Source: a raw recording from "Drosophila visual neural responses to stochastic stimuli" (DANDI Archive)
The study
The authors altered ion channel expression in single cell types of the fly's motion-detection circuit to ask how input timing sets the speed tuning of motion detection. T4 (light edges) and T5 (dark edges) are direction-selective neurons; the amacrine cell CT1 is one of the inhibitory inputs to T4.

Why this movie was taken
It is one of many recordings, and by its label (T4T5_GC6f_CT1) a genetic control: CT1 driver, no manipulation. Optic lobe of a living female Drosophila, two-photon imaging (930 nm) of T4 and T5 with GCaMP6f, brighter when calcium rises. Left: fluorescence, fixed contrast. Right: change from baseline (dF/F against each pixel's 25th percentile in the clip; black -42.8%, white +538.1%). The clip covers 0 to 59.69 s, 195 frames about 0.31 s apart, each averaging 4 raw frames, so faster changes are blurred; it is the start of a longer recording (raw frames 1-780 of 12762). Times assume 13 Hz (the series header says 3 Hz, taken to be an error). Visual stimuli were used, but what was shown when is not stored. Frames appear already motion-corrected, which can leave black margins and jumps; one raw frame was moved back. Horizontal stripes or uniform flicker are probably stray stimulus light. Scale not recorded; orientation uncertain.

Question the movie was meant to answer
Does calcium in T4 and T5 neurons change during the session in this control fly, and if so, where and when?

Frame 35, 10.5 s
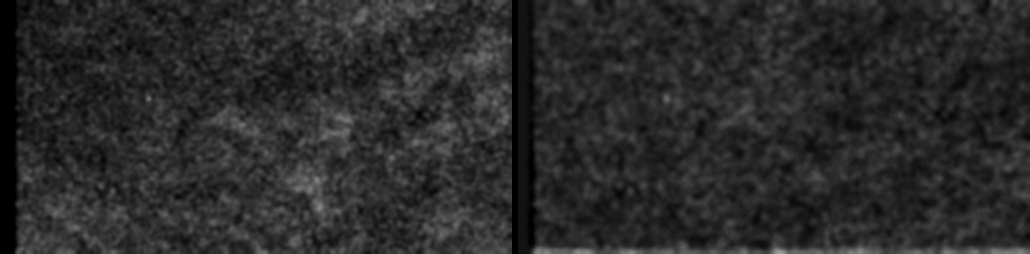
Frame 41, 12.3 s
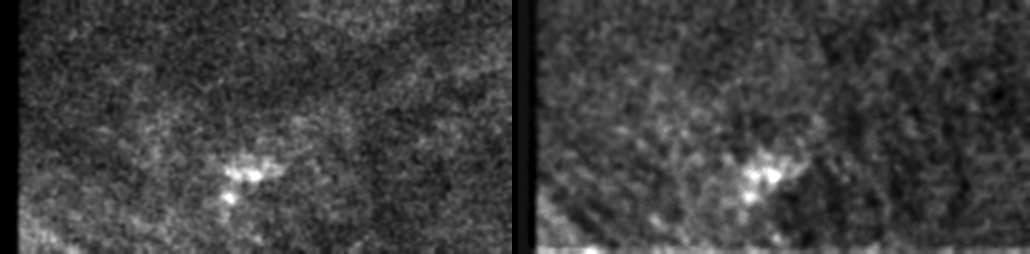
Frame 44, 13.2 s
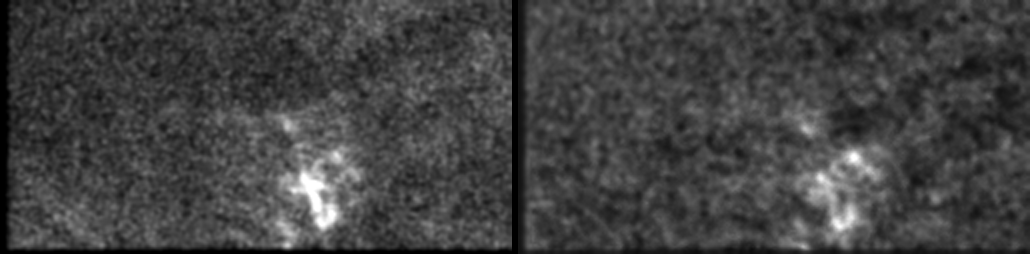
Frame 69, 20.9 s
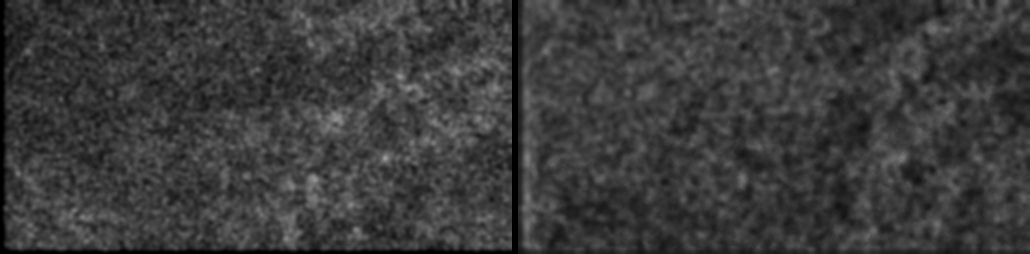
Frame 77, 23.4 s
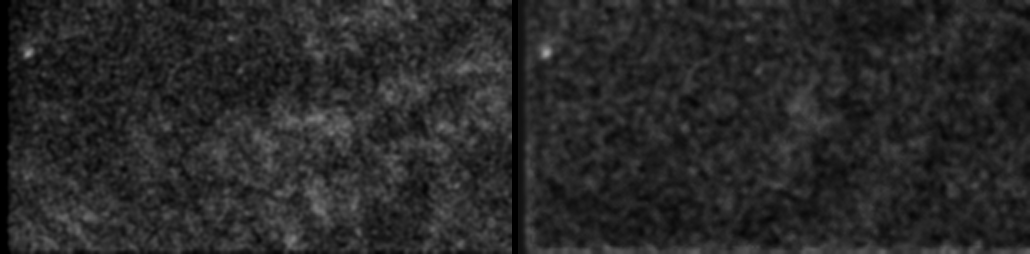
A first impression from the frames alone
Wave times are nearly mirror images within a background cycle that steps about every 12 s. From the notes, the background starts changing at about 8.3 s, just before 20.9 s, about 33 s, about 45.2 s and about 57 s, so roughly every 12 s. The first two waves run late in their ramps (first: about 3 to 6 s after onset of a roughly 6 s ramp). The last two run from about 0 to 3 s after onset. Reversing an edge across a fixed set of receptive fields predicts this mirror timing. Inference: even without the stimulus record, the clip may allow the edge schedule, the part of the display these columns view, and the mean response delay to be estimated, because times for opposite directions should add up to the crossing time plus twice the delay. That delay is relevant to a study of input timing. The ramp onsets are read by eye and are uncertain by several tenths of a second.

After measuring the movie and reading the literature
Fly motion cells replay a sweep in reverse
In three of six flies, patches of motion-sensing tissue light up in one order and then, about 22 seconds later, in the reverse order at nearly the same speed, as expected if an edge crosses the same part of the visual scene from opposite sides.

What could not be shown comes first. The reader asked for regular ramp onsets in tissue-free pixels. No such pixels could be identified, and in the darkest ones the intervals are uneven: 11.3-13.5 s by fits, 10.5-12.9 s by first departure. They average about 12 s, but the background alone is a poor clock. Nor does the mirror appear everywhere: three of six flies show it, one has no power, one has eight blocks with the wrong sign, and one has a single matched block.

Within those limits the mirror is real. The kymographs show waves 1 and 2 crossing the main movie's tissue one way and waves 3 and 4 the other. If an edge reverses at constant speed, early blocks should become late and the two times should sum to a constant. For waves 1 and 3, 70 blocks in 19 separate tiles give r = -0.90 (tile interval -0.96 to -0.81), slope -0.99 and a sum of 46.89 s with a spread of 0.27 s; shuffled pairs spread by 0.86 s. Waves 2 and 4 agree but rest on 17 blocks at a looser threshold. Same-direction waves correlate positively, with lags near 12.2 s. A second control and an Mi4 cacophony knock-down repeat the result, with sums of 47.22 and 46.87 s.

Could the processing have made it? The clip is an excerpt, frames average four raw frames, and registration left jumps. Averaging blurs times within 0.31 s and cannot reverse an order over 2.5 s. Display saturation clips the strongest wave, but removing saturated blocks or doubling block size changes nothing in the three positive flies. A single optical plane may mix layers, so "same receptive fields" means nearly the same region of space. Excerpting hides any later repeat of the sweeps.

The likely cause is light and dark edges swept in opposite directions across a retinotopic array of direction-selective cells. That cause, and the assignment to T4 and T5, is inferred, because no stimulus log is stored.

The extension to a response delay fails. The sum contains crossing time plus twice the delay. Wave 4 starts before the visible background change, and background-based sums differ between flies by seconds. Nothing can be said about CT1 or input timing.

The paper could not be opened. The nearest opened work, PMC8769539, already maps T4/T5 receptive fields from edges and corrects for delay; PMC13211874 opens recordings with such edges. What remains new is only that three archived movies show the reversal without a log. It reads out the stimulus and a known map, not new biology.

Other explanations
1) Self-generated waves, not stimulus driven: about 3%. Against: similar times in different flies and locking to background steps. Missing test: stimulus log or a no-stimulus recording, neither available.
2) Brightness responses to stray light or display luminance: about 3%. Against: background is broad, responses are local and ordered, and rising and falling backgrounds recruit tissue in the same order.
3) Motion or registration jumps: about 1% in the main movie; 479 has severe jumps (79 raw frames shifted) and could be partly distorted. Reversed order with about one-frame residual is not what jumps produce.
4) Window or selection effect: not supported; the same windows give positive same-direction correlations. The quiet-window control produced 0 matched blocks in 573 (0-4 elsewhere at z 3), so it excludes false detections but says little about correlation bias.
5) Moving bars or gratings instead of edges: about 3%; the maintained background plateau favours edges.
6) Not exactly the same receptive fields: opposite-direction cells lie in different layers and a block may mix them. In 479 the sum drifts with position (47.04 to 47.35 s) and w1/w2 splits into off-diagonal clusters (r=0.64). This narrows the claim to nearly the same region of space.

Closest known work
Nearest, opened: PMC8769539. T4/T5 GCaMP6f, ON and OFF edges in several directions, receptive-field centres by back-projection with an explicit correction for neural and indicator delay (9.6 degrees, from static versus moving stimuli). Same: edge timing reports receptive-field position and is confounded by delay. Differs: known stimuli; no sum over opposite sweeps in the passages read.
PMC13211874, opened in passages: T4/T5 recordings start with ON and OFF edges in four directions for automated region selection. Same kind of protocol, no mirror-time analysis seen.
PMC5047565, opened in passages: T4/T5 terminals form topographic maps of motion direction; gratings, not sweep timing.
PMC8658541, opened in passages: tomographic receptive fields; no opposite-direction delay cancellation seen.
Cancelling delay with opposite drifts is, from memory, standard in phase-encoded mapping; searches did not return it, so a lead only.
Left as new: only the demonstration in archived, log-free movies, 3 of 6 flies.

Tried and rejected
Background as a clock: breakpoint fits (failed in 580 and unstable in 291), tile percentiles, level-crossing sums and first departures are all uneven or contaminated. Mirror in 291, 422 and 580: no power, too few blocks, none. In 291 r changes from -0.23 to -0.50 or +0.12 with block size and saturation cut, so no reading is taken. Saturation as cause of the mirror: rejected, unchanged without saturated blocks in all three positive flies. The 59 s response as a repeat: 45.8 s does not match four epochs (48.8 s); 24.9 s only loosely matches two (24.4 s), and few blocks respond; another axis is a guess. CT1 comparison for delay: not possible.

